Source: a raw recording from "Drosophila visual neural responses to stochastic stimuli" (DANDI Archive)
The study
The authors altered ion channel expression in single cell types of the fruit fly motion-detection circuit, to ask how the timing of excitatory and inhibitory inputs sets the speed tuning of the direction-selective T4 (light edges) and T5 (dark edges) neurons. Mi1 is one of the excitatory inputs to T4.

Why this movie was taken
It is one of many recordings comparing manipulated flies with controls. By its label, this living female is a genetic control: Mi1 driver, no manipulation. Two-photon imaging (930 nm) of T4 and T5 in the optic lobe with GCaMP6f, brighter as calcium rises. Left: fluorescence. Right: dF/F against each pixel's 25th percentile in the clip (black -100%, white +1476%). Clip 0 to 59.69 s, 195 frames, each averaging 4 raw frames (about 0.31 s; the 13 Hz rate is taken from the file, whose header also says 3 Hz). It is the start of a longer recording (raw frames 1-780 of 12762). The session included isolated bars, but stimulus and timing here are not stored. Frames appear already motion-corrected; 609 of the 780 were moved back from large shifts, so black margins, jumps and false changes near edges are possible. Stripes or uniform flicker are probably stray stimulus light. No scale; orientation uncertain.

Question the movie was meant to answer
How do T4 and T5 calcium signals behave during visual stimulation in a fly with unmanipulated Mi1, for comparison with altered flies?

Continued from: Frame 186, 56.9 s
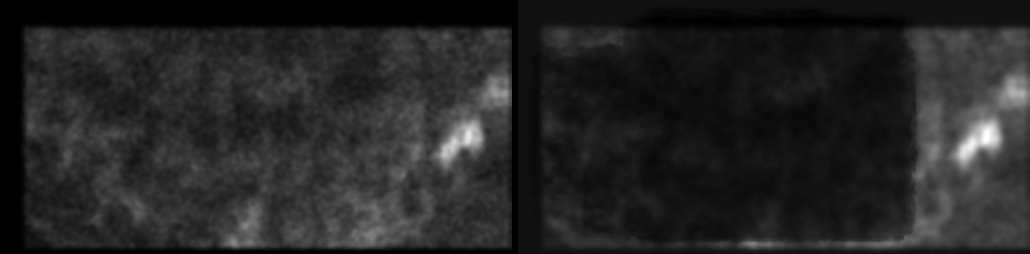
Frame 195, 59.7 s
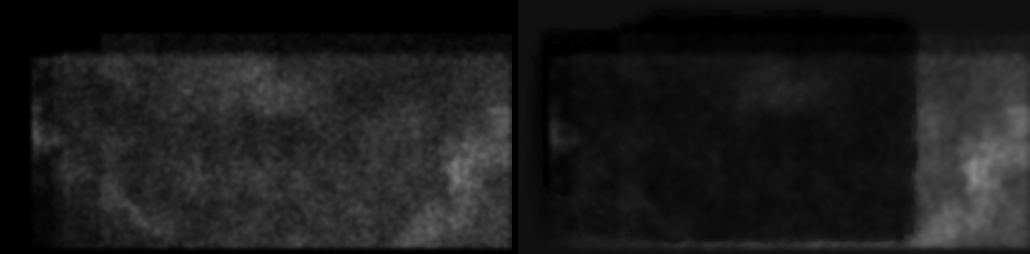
The compact group of T4 and T5 neurites holds high calcium for about 1.6 s and then clears it, and no wave spreads inward. The signal extends to neighbours below, so that the two lobes become a ring around a dim core by 58.5 s. It keeps its place despite the large shift before 58.5 s, so this is not tissue sliding past. The smaller patch beyond it varies with sharpness but is still bright at 58.2 s, and fades from 58.5 s.

The response repeats the hooked structure's earlier one in shape and in duration, about a second and a half each time, which favours a recurring stimulus acting on the same columns. It outlasts the brief local peaks of the waves, perhaps because adjacent neurites respond in turn or the stimulus lingers there.

The group is brightest at 58.2 s, dims by about a quarter at 58.8 s and by about 40% at 59.1 s in nearly the same position, while the central patch stays visible. That favours calcium clearing after excitation ends, although softer focus or depth movement may exaggerate the fall. By 59.7 s only a weak glow remains, further blurred by mixed frame positions.

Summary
T4 and T5 neurons compare excitation and inhibition from neighbouring points in visual space, so, from other work, a light or dark edge moving in their preferred direction raises their calcium. Here four ordered waves of calcium cross the neuropil, each in about 1.5 to 2.5 s. Two run in one direction, starting at 11.7 and 24.0 s, and two run the opposite way, starting at 33.5 and about 46 s. Each pair is 12.3 s apart. Groups dim behind each front while the tissue stays aligned. Opposite waves follow different neurites, the first pair along the lower rim and the second in a band inside it. One hooked group responds for about 1.5 s from 8 s and again from 56.9 s. The side where the reversed waves began gives a local response after each (peaks near 37.4 and 50.2 s). Scattered groups also rise without a front at 28.6 to 32 s and 52.3 to 54.2 s. Between events, as from 40 to 45 s, nearly all neurites rest.

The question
The movie answers the question in good part. With unmanipulated Mi1, T4 and T5 show brief, local calcium rises that pass in order through neighbouring neurites, in both directions, from a quiet baseline. The waves are probably visual responses. In recordings from other control flies in the same dataset, ordered fronts appear at nearly the same clip times and reverse at the same point, most clearly in two flies and weakly or incompletely in two others. A shared stimulus sequence explains this better than tilt or movement in depth, though these can still distort amplitudes and shapes. Signal in the waves falls by half in about 0.3 to 0.6 s, which overlaps GCaMP6f's own decay (dissociation at 1 to 5 per second at 20 °C, PMC5138832), so the fall does not time inhibition. The clip cannot give speed or direction in visual space, response delay, T4 versus T5 identity, or any effect of Mi1, because the stimulus is not stored and no Mi1-altered fly was compared. Much border dF/F is unreliable.

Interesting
1. Opposite waves light different neurites. Maps of the two waves in one direction resemble each other (correlations 0.53 and 0.41), but maps of opposite waves do not (-0.36 to 0.06). T4 and T5 subtypes with opposite preferred directions end in different lobula plate layers (PMC7069908), so this may be direction selectivity seen directly. Confidence is moderate, because the field of view differs between waves and the pattern was clear in only one of two other controls tested. Test it by imaging single subtypes during logged bars in both directions.

2. The neurites where each reversed wave began responded again, starting about 3.4 s after that wave first appeared, without a crossing. This could reflect a bar's trailing edge, a new local stimulus or movement in depth. Confidence is moderate for the repeat, low for the cause. Test it with single edges and bars of different widths, alongside a calcium-independent red marker.

3. The scattered rises at 28.6 to 32 s and 52.3 to 54.2 s had no counterpart in four other controls, whereas the hooked group's two responses fell when those flies also had local rises. The scattered activity may therefore be specific to this fly, from its receptive field positions, its own movement or tissue moving in depth. Confidence is low for the cause. Test it by repeating the stimulus in one fly while tracking its behaviour and brain motion.

